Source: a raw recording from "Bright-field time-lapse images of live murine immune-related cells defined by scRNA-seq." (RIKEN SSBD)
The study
Single live mouse cells were filmed in bright field, then isolated with an automated cell picker and profiled by single-cell RNA sequencing, which gave each cell its type. One set covers three cell lines (T cell, leukemia, hematopoietic progenitor), the other primary blood CD4+ T, CD8+ T and B cells.

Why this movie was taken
It is one of many recordings pairing a cell's appearance over time with its sequenced type; it was not chosen for a particular event. The central cell was typed as the leukemia line; the lines were apparently imaged as a mixture (inferred from the file name). Any other cell in view is of unknown type. Greyscale transmitted light, Nikon Ti2-E, 20x objective, one focal plane, no fluorescent marker; brightness is optical contrast and depends on focus. 30 frames, 1 min apart, 0 to 29 min. The field is a 32 x 32 µm crop, enlarged 4x (0.08 µm per pixel as shown), with fixed contrast and no frames dropped or averaged. The crop appears re-centred on the cell in each frame, so travel across the dish cannot be read and neighbours may shift. No treatment is recorded; medium, temperature and substrate are unknown.

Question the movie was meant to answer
What do the shape, outline and internal texture of a live cell of this line look like over half an hour, and do they change?

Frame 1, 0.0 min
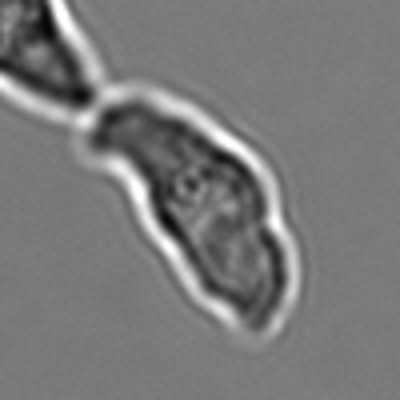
This is a mouse leukemia cell, a blood-lineage cell that would be expected to round up if it were unattached and its cortex pulled evenly. That cortex is a thin actin-myosin layer under the plasma membrane. Where actin polymerises the edge can push outward, and where myosin contracts it draws in, so the outline is a readout of how these forces are distributed. Inside lie the nucleus, which fills much of the volume in many leukemia cells, and cytoplasm with mitochondria, vesicles and granules. With no label, contrast comes from refractive index and focus, so organelles cannot be named with certainty. The recording asks whether this shape and texture hold or change over half an hour, before sequencing gives the cell its identity.

At the start the cell is far from round: it is drawn out to roughly 22 µm by 9 µm, which suggests a polarised, probably adherent or crawling state. A notch in one flank may mark local cortical contraction or a fold between lobes. Small granules, one of them ringed, cluster mid-cell, while the ends look smoother; the nucleus has no clear border. One narrow end meets the pointed tip of a neighbour of unknown type. This could be adhesion, chance contact, or the remnant of a division, and one frame cannot decide, nor show which end leads.

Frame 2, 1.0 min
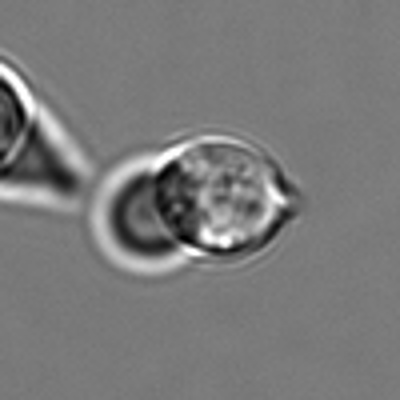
The cell has pulled its elongated body into a compact one within a minute, probably by strong actomyosin contraction together with loss of grip on the dish. The granular part is now a near-round mass about 10 by 9 µm, the flank notch is gone, and the mottled contents are packed inside it. A small pointed stub at the end away from the neighbour may be a retracting process or the last point of attachment.

Toward the neighbour, the cell carries a smooth, round lobe about 7 µm across with almost no granules. Its firm rim and broad, soft outer edge suggest a thick lobe standing off the dish, so a flat actin-driven lamella is unlikely. It could be a bleb, cytosol pushed out as contraction raises internal pressure. It could also be a uropod, the contracted rear knob of a polarised leukocyte: other cells of this line in the same dataset carry a similar smooth knob opposite a ragged front, often trailing a fibre. Its edge now stands clear of the neighbour's tip, so the earlier contact was weak or temporary. The neighbour also shows a new curved boundary behind a smooth tip, so a shared disturbance or a focus shift may contribute.

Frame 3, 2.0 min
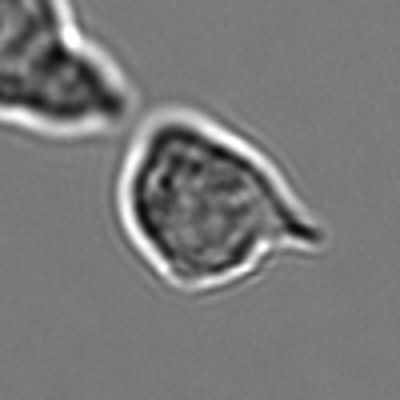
The cell has merged its two-part shape into one broad body with a narrow process, a polarised layout whose direction is not yet clear. The smooth lobe and the boundary behind it are gone, and mottled contents now reach close to the broad edge facing the neighbour. Either organelle-bearing cytoplasm flowed into the lobe, as happens when a bleb is stabilised or a contracted rear knob relaxes, or the lobe was withdrawn and the body respread; a minute between frames hides which.

The stub at the opposite end has become a thin process about 4 µm long, with a concave flank at its base. It could be a rear tail that still grips the dish, or a retained piece of a leading edge; other cells of this line throw out similar spikes on the side opposite their rear knob. Re-centring prevents testing for actual forward travel.

The neighbour also lost its inner boundary and filled with texture toward its tip. Similar changes in both cells keep a focus shift possible for the interiors, though not for the reshaped outline.

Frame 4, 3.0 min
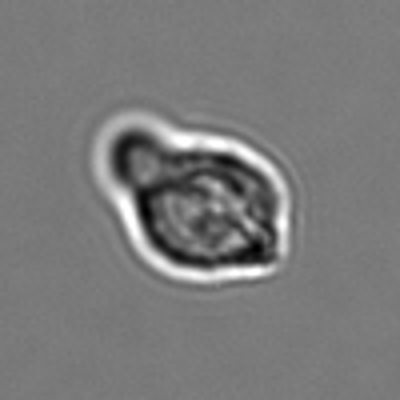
The cell has pulled in its thin process and carries a lobe again at the opposite end, so its cortex is still being remodelled within a minute. The process survives only as a blunt, dense corner, probably because its grip failed and myosin drew it into the body, now about 12 by 9 µm. The lobe is smooth, about 4 µm wide and joined by a slight neck, on the same side as the one at 1 min. Its firm rim and return to the same side make it look like a uropod-like rear knob that was briefly opened and pinched off again. A bleb recurring at one weak patch of cortex would look similar in a single frame.

Inside, curved bands and a streak toward the corner may mark a membrane fold or the nuclear edge, sharpened by focus.

The neighbour has left the field, a relative separation of roughly 10 µm if tracking stayed on the same cell, so any adhesion did not last. Either cell could have moved, so which end leads is still unproven.

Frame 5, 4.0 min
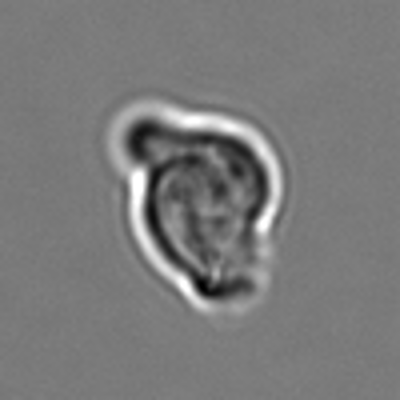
The cell is narrowing its smooth lobe and spreading a thin sheet at the opposite end, so a front and a rear are becoming distinct: the sheet probably leads and the firm lobe is probably a uropod-like rear. Near the old dense corner, a new patch about 4 to 5 µm across has a ragged, faint edge. Low contrast there suggests a thin, flat layer, probably an actin-driven lamella pressed to the dish, although a focus difference at that edge could look similar. A full, rounded bleb would be expected to keep a sharper rim.

The lobe has shrunk to a blunt, hooked stub that merges broadly with the cytoplasm along the adjoining flank. Shortening or relaxation of a contracted rear would do this, as would bleb retraction by a rebuilt actomyosin cortex. A curved boundary beneath it may be a membrane fold or the nuclear edge.

In polarised leukocytes, Rac-driven actin assembly at the front and RhoA-ROCK-driven contraction near the uropod reinforce each other (PMC7073024), which could hold these two ends apart. Actual travel remains untested.

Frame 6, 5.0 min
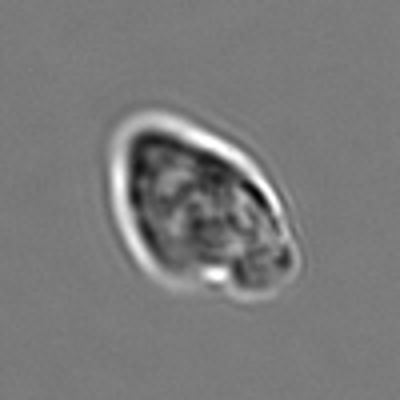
The cell has smoothed its rear lobe into a blunt pole and is pushing cytoplasm into the opposite protrusion, so the front-rear layout that appeared at 4 min has held for another minute. The hooked stub is gone, and that pole now has mottled contents almost to its firm edge. Contraction there may help drive cytoplasm forward, though the cell could also simply have respread.

The ragged sheet has become a rounded lobe about 5 µm wide that contains dark granules, so organelle-bearing cytoplasm has probably entered it. This makes it more like a filling pseudopod or a stabilised bleb than the flat lamella I proposed. Its weaker edge contrast suggests it is still thinner than the body. A sharp cleft on one flank marks its base, perhaps where the cortex is constricted or the membrane folds.

The curved inner boundary vanished with the stub, which favours a membrane fold over the nuclear edge. Travel remains untested.

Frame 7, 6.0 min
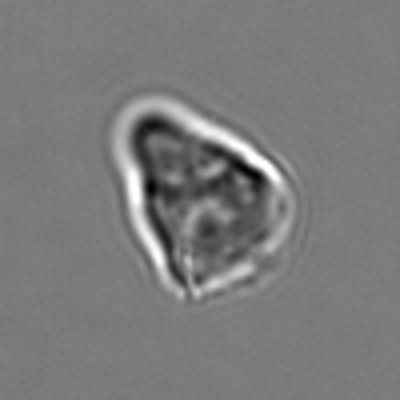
The cell has widened its one-sided protrusion into a broad front and narrowed the opposite pole, giving a wedge shape that strengthens the case for front-rear polarity. The separate lobe and the cleft at its base are gone, and one face about 11 µm wide now spans that end. Actin polymerisation along this face probably spread it sideways, while contraction may have squeezed the narrow pole and straightened the flanks behind it; re-spreading alone could look similar.

The broad edge is faint and partly doubled, with a fringe about 1 µm deep outside the textured cytoplasm. This suggests a thin margin over the dish, though a sloping edge out of focus could do the same. A spreading, thin-edged face fits a lamella or pseudopod better than the stabilised bleb I allowed at 5 min.

A fine streak from one front corner runs into an inner arch. It may be a membrane fold, perhaps left by the closed cleft, or part of the nuclear edge. The protrusive side has now persisted for about two minutes, but travel is still untested.

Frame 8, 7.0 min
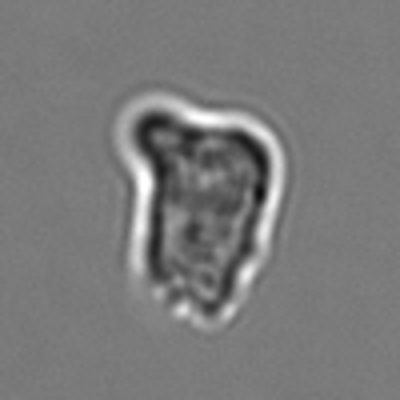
The cell has traded its broad front for a narrower one and stretched to about 16 by 9 µm, so it keeps its polarity while redistributing its protrusion. One corner of the wide face has been drawn in, while the other, where the streak ended, has extended into a blunt tip. Actin assembly probably became concentrated there as the rest of the margin retracted, which would turn the front, though whole-cell rotation could contribute. A ragged edge with small beads beside the tip may be ruffles or retracting folds; the wide, faint fringe seen at 6 min is gone.

At the opposite end, the narrow pole has become a rounded knob about 4 µm wide, set off by concave flanks as the shoulder beside it bulged. Local contraction or cytoplasm shifting into the body could produce this uropod-like shape, but travel is still untested.

The inner arch and streak have disappeared, making a transient membrane fold likelier than a nuclear edge, although focus could also hide them.

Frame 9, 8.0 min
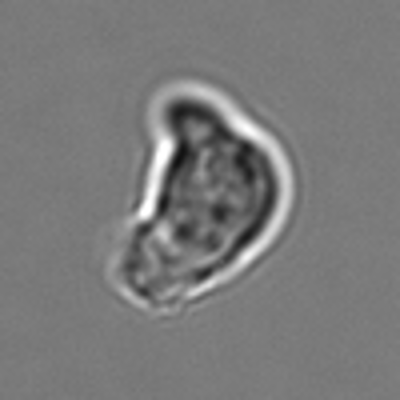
The cell has bent into a crescent and turned its protrusive end the other way, so the front is still steering but has stayed on the same general side since about 4 min. The blunt tip from 7 min has been absorbed into a smooth, bulging outer flank, while a new protrusion about 6 µm wide has grown from the ragged side. That ragged edge was therefore more likely active ruffling than the retracting folds I also allowed. Actin assembly probably shifted there as tension pulled in the old tip. Rotation may add to the turn, but the curved body shows real reshaping.

The protrusion has a faint outer margin and coarse internal texture, as expected of a thin pseudopod receiving cytoplasm. A sharp step at its base resembles the cleft at 5 min and may be a local constriction or fold.

The opposite knob persists as a smooth, broader pole, supporting a uropod-like rear. An inner line along the bulging flank could be a nuclear edge or another fold.

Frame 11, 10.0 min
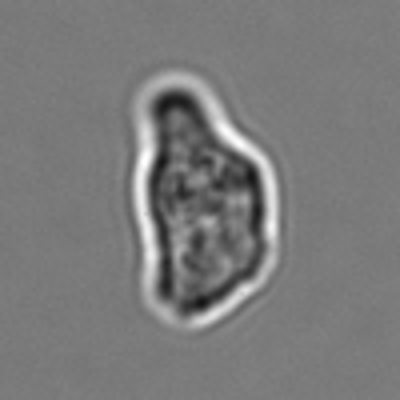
The cell first shortened and then stretched again along the same axis, so its polarity survived a contract-and-extend cycle. By 9 min the crescent had become a compact body about 15 by 12 µm. Its ragged protrusion had become a smooth, blunt front, and one flank bulged above a sharp notch. Actomyosin tension probably drew in the thin margin and pressed cytoplasm into the bulge. By 10 min the cell is about 18 by 9 µm, the bulge has flattened and the notch has filled. The front is now an oblique edge with a firmer outline than at 8 min, which suggests a thicker margin with less active ruffling, though focus could sharpen it.

The opposite knob was pinched by a neck at 9 min, then opened into a tapered pole with fine texture reaching into it. Its persistence since 7 min supports a uropod-like rear, although actual travel is untested. A rounded inner border in the bulge at 9 min has vanished, so neither it nor the earlier flank line establishes the nuclear edge.

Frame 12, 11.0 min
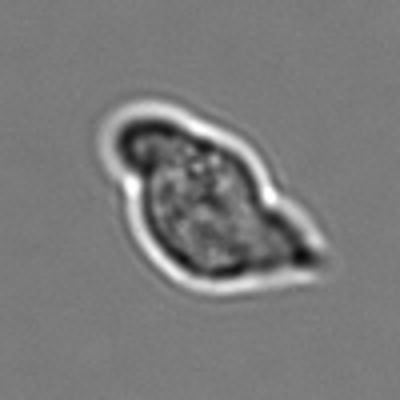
The cell has gathered its body into a rounder mass about 10 µm across and drawn its supposed front into a wedge, so the cortex is still pulling unevenly. The oblique front face of 10 min is gone. In its place, a process about 6 µm long tapers to a faint, open-edged point, and a notch marks one side of its base. Actin may have narrowed growth into a thin pseudopod, or the body may have contracted while this tip kept its grip. A pointed taper fits the second at least as well, so calling this end the front is less secure than before.

The opposite knob persists but has bent and is again undercut on one flank, probably by renewed local contraction. Because both ends turned the same way, by roughly 50 degrees, whole-cell rotation probably contributed to the new axis.

Coarse contents stay in the body while the wedge is smoother, suggesting it is too thin or crowded for organelles. Small bright spots near the knob's base may be vesicles or lipid droplets brought into focus.

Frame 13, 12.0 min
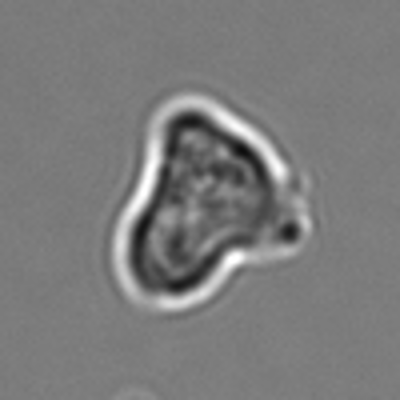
The cell has gone from two opposed ends to three corners, so tension and protrusion are now competing at several cortical sites. The wedge has flattened into a faint, ragged sheet about 6 µm wide and 3 µm deep, with a dense bead at one corner that is probably the dark tip from 11 min. Branched-actin growth may have spread a thin, ruffling lamella there. Alternatively, the body's thicker edge, now visible as a rounded border behind the sheet, may have pulled back and left attached membrane. The broad, open margin weakens the tapered, gripping-tail reading without excluding it.

The cell also has a new firm-edged lobe about 7 µm wide on a flank beside the sheet. Its textured contents suggest it filled with organelle-bearing cytoplasm, perhaps displaced from the wedge or pushed by contraction elsewhere. The old knob has lost its undercut and probably widened into the third, blunt corner, although a turn could have made it the new lobe. The persistent uropod-like rear is therefore less secure.

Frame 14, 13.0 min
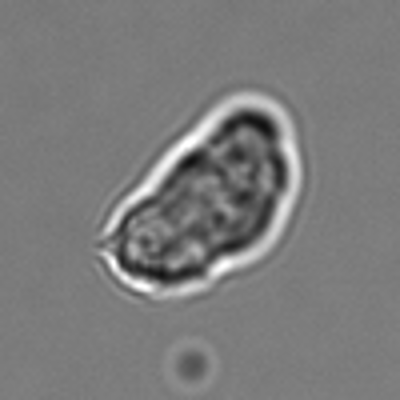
The cell has resolved its three competing corners into a single axis, withdrawing the ragged sheet and stretching to about 17 by 9 µm. The sheet and its dense bead are gone, and that flank is now smooth and firm-edged. Actomyosin tension probably pulled the thin margin in while the two firm lobes became opposed, organelle-filled poles, although rotation hides which lobe became which. The sheet was therefore short-lived, and the front I followed from 4 min has not lasted as a stable structure.

One pole now carries a spike about 2 µm long, either a retraction fibre still gripping the dish or a new filopodium. A faint particle beyond the cell shifted by roughly 5 µm relative to it, as if the cell had moved toward this pole. That would favour a leading filopodium, but the particle may be drifting.

Dark granules and a ringed spot now stand out along the body, probably organelles redistributed by the reshaping, or brought into focus.

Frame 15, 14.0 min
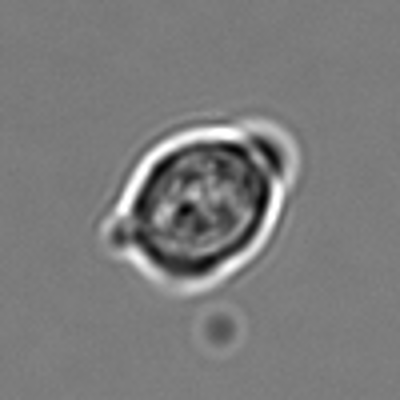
The cell has pulled its two-pole body into a nearly round one of about 11 by 10 µm, repeating the fast contraction seen at 1 min, probably as myosin tension rose around the cortex and adhesion weakened. The far pole now carries a smooth, granule-free cap about 5 µm wide and 2 µm high, with the body's border continuing beneath it. It lies within about 20 degrees of the firm, broad pole of 13 min, so it is probably that uropod-like rear, shortened and partly overlapped by the rounded body. A new bleb, with pressure lifting the membrane off its cortex, or an overlapping fold could look the same.

At the opposite pole, the spike has become a bead roughly 2 µm across on a narrow base. Such shortening fits a retracting attachment or small bleb better than a growing filopodium, so the leading-tip reading of 13 min weakens. The faint particle shifted another 4 µm relative to the cell, again as if the cell moved toward the beaded pole, but uneven contraction and particle drift could both contribute.

The coarse contents are now packed inside the round body, with no clear nucleus.

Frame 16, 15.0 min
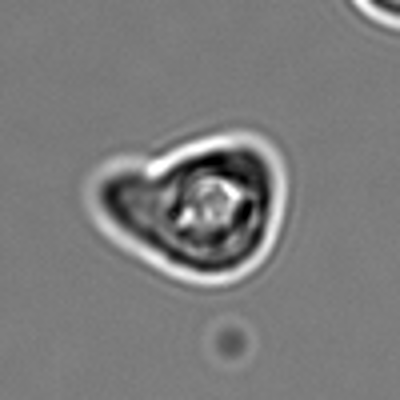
The cell has broken its round shape again by pushing out a broad lobe near the former beaded pole, while the smooth cap opposite is no longer visible. The lobe is about 5 µm long, with a notch on one side of its base, and stretches the cell to about 15 by 11 µm. Its smooth contents suggest that cytosol entered first while organelles stayed in the body, through pressure-driven expansion at a weak cortex or an actin-rich pseudopod. Its firm, broad edge also resembles the rear knob, so a large turn that swung the knob round cannot be excluded. Growth there makes the bead likelier a small protrusion than the retracting attachment I favoured at 14 min, unless the lobe arose beside it. The cap may have been drawn in, hidden behind the body, or, if it was a bleb, retracted by a rebuilt cortex.

A refractile, ring-like region about 5 µm across now stands out in the body. It may be nuclear, vesicular or a membrane fold, or reflect changed thickness or focus.

The faint particle shifted only about 1.4 µm, so the apparent travel slowed. A cell of unknown type has entered on the side opposite the lobe, probably by its own movement.

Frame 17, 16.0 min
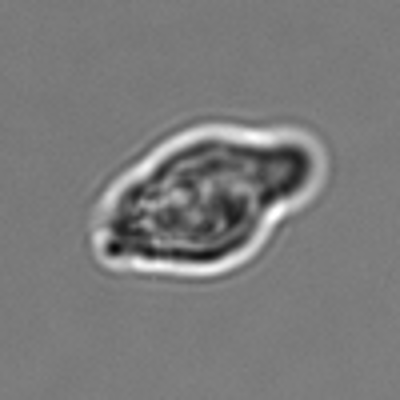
The cell has stretched along a lengthwise axis again, to about 18 by 9 µm, with a knob at the pole that was smoothly rounded a minute ago, while filling or absorbing the lobe opposite. The knob is about 5 µm wide, largely free of coarse granules and set off by concave flanks. It lies within about 20 degrees of the cap seen at 14 min, so it is probably the same uropod-like rear, re-formed as the body lengthened and a cortical neck tightened. A fresh bleb at that pole, or a large rotation bringing the old lobe round, is less likely but cannot be excluded.

The other pole now has granules almost to its faint, uneven margin and a dense bead at one corner. This fits organelles following cytosol into the 15 min lobe, perhaps beside a ruffle or a remaining attachment.

The refractile ring has dispersed into mottled contents, so it was probably a product of thickness, folding or focus. A curved inner border along one side might be the nuclear edge.

The particle and the second cell are both gone from view. One shared shift would have to be large, so independent movement or defocus is possible and travel remains untested.

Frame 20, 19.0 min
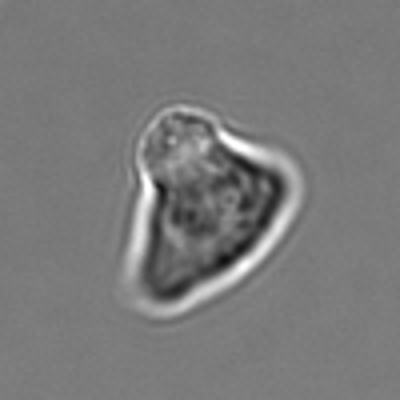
The cell has gone through another protrude, round up and re-protrude cycle in three minutes, rebuilding its front while the opposite pole stayed nearly in place through the rounding. By 17 min the end with the dense bead had spread into a faint, ragged sheet about 7 µm wide, supporting the ruffle I allowed at 16 min, while the opposite knob shrank into a corner. By 18 min the cell was nearly round, about 11 µm across, with dark streaks converging where the sheet had been. These are probably membrane folds left as actomyosin tension pulled it in. A smooth cap stood at the same pole as the 16 min knob and the 14 min cap, within about 20 degrees. One persistent uropod-like rear therefore explains it better than a new bleb pressed out by contraction.

Now the cell is wedge-shaped, about 16 µm long, with a lobe some 6 µm wide. Its weak rim and visible granules suggest thin, organelle-bearing cytoplasm, hence a pseudopod or filled bleb. It lies roughly 100 degrees from the withdrawn sheet, so protrusion probably restarted at a new site, though rotation cannot be excluded. Of the two firm corners, the one nearest the former cap may be the rear, but it is not roughly opposite the new front, so the axis is unsettled.

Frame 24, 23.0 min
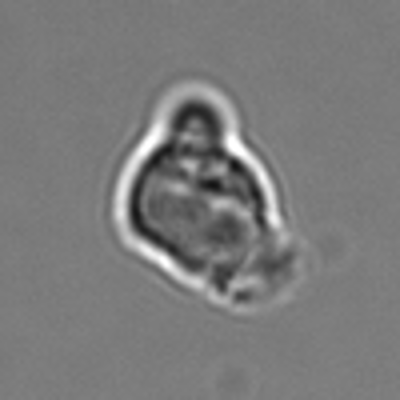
The cell has restored a clear front-rear axis and held it for about three minutes, with the front rebuilt and a smooth knob kept at the rear. At 20 min it carried a beaded, ragged sheet about 9 µm wide, probably a ruffling lamella, with the knob roughly opposite. By 21 min the sheet had gone and the cell had stretched to about 18 µm. The knob has persisted since, shortening after 21 min, as a uropod-like rear held by local contraction would.

At the other end a faint lobe appeared at 22 min; now one about 6 µm wide lies across the same face. Actin-driven protrusion probably shifted sideways while the rear stayed put.

Granules now gather near the knob, beside a smoother region about 8 µm across that has been hinted at since 21 min. This could be the nucleus, which in fast amoeboid leukocytes usually lies ahead of the centrosome and organelles (PMC12307229), though focus may exaggerate it. From 22 to 23 min one faint particle shifted only about 1 µm relative to the cell, while the spots seen to one side of it, if they are one particle, shifted about 10 µm. Particles here may therefore drift independently and give no reliable reading of travel.

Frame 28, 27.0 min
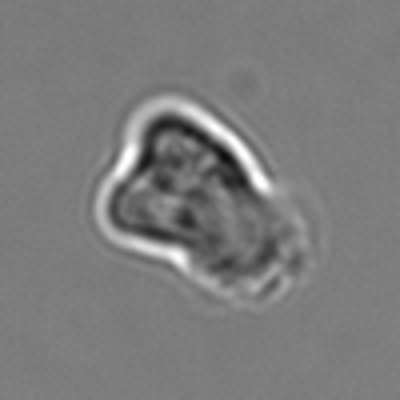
The cell kept its uropod-like knob for three more minutes while the opposite margin was rebuilt repeatedly, so the rear was the steadier end, and at 27 min its neck opened. The 23 min lobe gave way at 24 min to a faint, ragged sheet on a rounded body, then to two knobbly projections at 25 min and a thin ridge or fold at 26 min. Actin probably kept assembling there between contractions. The axis turned as the front shifted, with the knob swinging round to stay roughly opposite, by steering or whole-cell rotation.

Now a broad, faint front carries mottled contents nearly to its beaded edge. Behind it are two firm lobes with a concavity between. The granule-containing one lies within about 20 degrees of the 26 min knob and is probably that knob, widened as its neck relaxed, so the front-rear axis survived.

The smooth region was gone by 24 min, weakening my nuclear reading. A particle came about 2.5 µm closer to the front by 25 min, but one now beside the rear may be different, so travel remains unproven.

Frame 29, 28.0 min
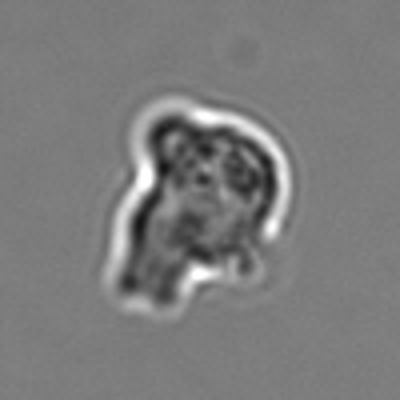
The cell has withdrawn most of its broad front and extended a process from the flank beside it, shifting protrusion to another site within a minute. The former front survives as a small beaded hook about 2 to 3 µm across, probably a ruffle or adhesion remnant left as actomyosin tension pulled the margin in. The body behind it has rounded to about 11 µm.

The new process is about 5 µm wide, with a squared, weak-edged tip and a dense bead at one corner. It lies on the same side of the persistent concavity as one of the 27 min rear lobes, so that lobe probably elongated into a pseudopod, although rotation may have helped. The other lobe has narrowed into a knob with granules at its base, in the same place as the widened knob of 27 min. The new process lies about 120 degrees from it, so the front has turned well to one side while the rear re-tightened.

A dark oval cluster in the rounded flank may be gathered organelles or a fold brought into focus. The faint particle now lies about 2.5 µm farther off, as if the cell moved toward the process, but it may be drifting.

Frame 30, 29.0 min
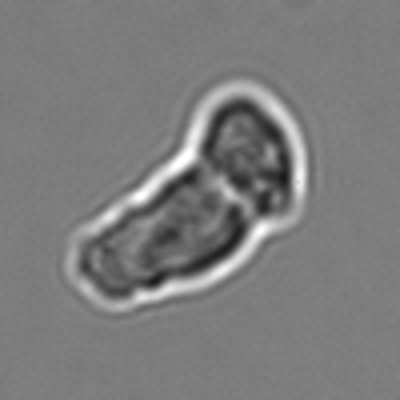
The cell has committed to the process begun at 28 min, stretching into a body about 13 µm long behind a blunt, now firm-edged front. Actin assembly probably lengthened the process while cytoplasm moved in, as mottled contents now reach nearly to its end, and tension absorbed the beaded hook.

At the opposite end, a lobe about 9 by 6 µm is set off by a waist on both flanks and a refractile band across the cell. Dense contents crowd beside the band. A contracted cortical ring in front of a large uropod-like rear would look like this, and another cell of this line formed a similar deep waist that was gone a minute later. An overlapping neighbour or division is possible, but the total outline is only about a tenth larger than at 28 min, which favours one reshaped cell. The lobe may have formed from the old knob, the rounded flank, or both.

The faint particle shifted about 6 µm farther off, again as if the cell moved process-first, though drift remains possible. Over half an hour, the front and internal texture kept changing within minutes, a smooth rear pole could be followed for most of that time, and no nuclear edge was ever secure.

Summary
This leukemia cell behaved like a polarised amoeboid cell that kept rebuilding its front around a longer-lived rear. Actin probably pushed out the thin, ragged margins, while myosin tension in the cortex drew them in and moved cytoplasm between lobes. The cell began elongated (0 min, about 22 by 9 µm) with one end touching a neighbour, then compacted by 1 min with a smooth lobe on that side. From 3 to 11 min a smooth lobe or pole stayed on one side while protrusions formed and were withdrawn mostly opposite it. Three corners competed at 12 min before a single axis returned at 13 min. The cell was nearly round at 14 and 18 min, yet a smooth cap remained at the same pole each time, and the cell re-extended within a minute or two. From 20 to 26 min that end was a clear knob resembling a uropod, the contracted rear of a crawling leukocyte. Its neck opened at 27 min, then a flank process grew and the cell ended long and waisted (29 min). The rear turned by about 50 degrees or less between frames where it could be followed; it was lost at 2 and 15 min and ambiguous at 12 and 19. Without labels, the mechanisms are inferred.

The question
The movie answers clearly for outline and only partly for internal texture. The front changed nearly every minute: ragged sheet at 4 min, filled lobe at 5, wedge at 6, sheets at 12, 17 and 20, projections at 25 and a squared process at 28. The smooth rear pole, by contrast, recurred on the same side or turned gradually. Three other cells of this line in the dataset show the same plan, a smooth rear knob, often trailing a fibre, opposite a ragged, changing front. One T-line cell sampled stayed near-round, and one progenitor-line cell was rounded with a small knob, so the knob alone does not identify the line. The interior stayed mottled, with granules that shifted or sharpened, while the knob was often smooth. One focal plane cannot separate organelle movement from thickness or focus, and no nuclear border was secure. Re-centring hides travel, particles may drift independently, and one-minute gaps hide intermediate steps. The neighbour's disappearance at 3 min leaves slight doubt about tracking.

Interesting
1. The rear outlasted many fronts, and apparently survived rounding. Rear contraction driven by RhoA and ROCK, which helps maintain leukocyte polarity (PMC7073024), could hold the axis while the front steers. Fairly sure of the pattern, unsure of the cause. Test with actin and myosin reporters, uncropped tracking and ROCK inhibition.

2. The smooth lobes or caps seen with rounding at 1, 14 and 18 min may be the retained rear rather than new blebs pressed out by contraction, because those at 14 and 18 min share the pole of the 16 min knob. Moderately sure for 14 and 18 min, less for 1 min. Test with a uropod marker such as ezrin or moesin and a membrane dye at one-second intervals, with and without blebbistatin.

3. At 29 min a waist and refractile band crossed the cell. This could be a contracted ring, a membrane fold, late division or an overlapping second cell, which would also mix two cells in one sequenced sample. One reshaped cell seems likelier, with moderate confidence: the outline grew only about a tenth, and another cell of this line formed a similar waist that was gone a minute later. Test with later frames, DNA and membrane dyes, a focal stack, and doublet checks of the sequencing data.

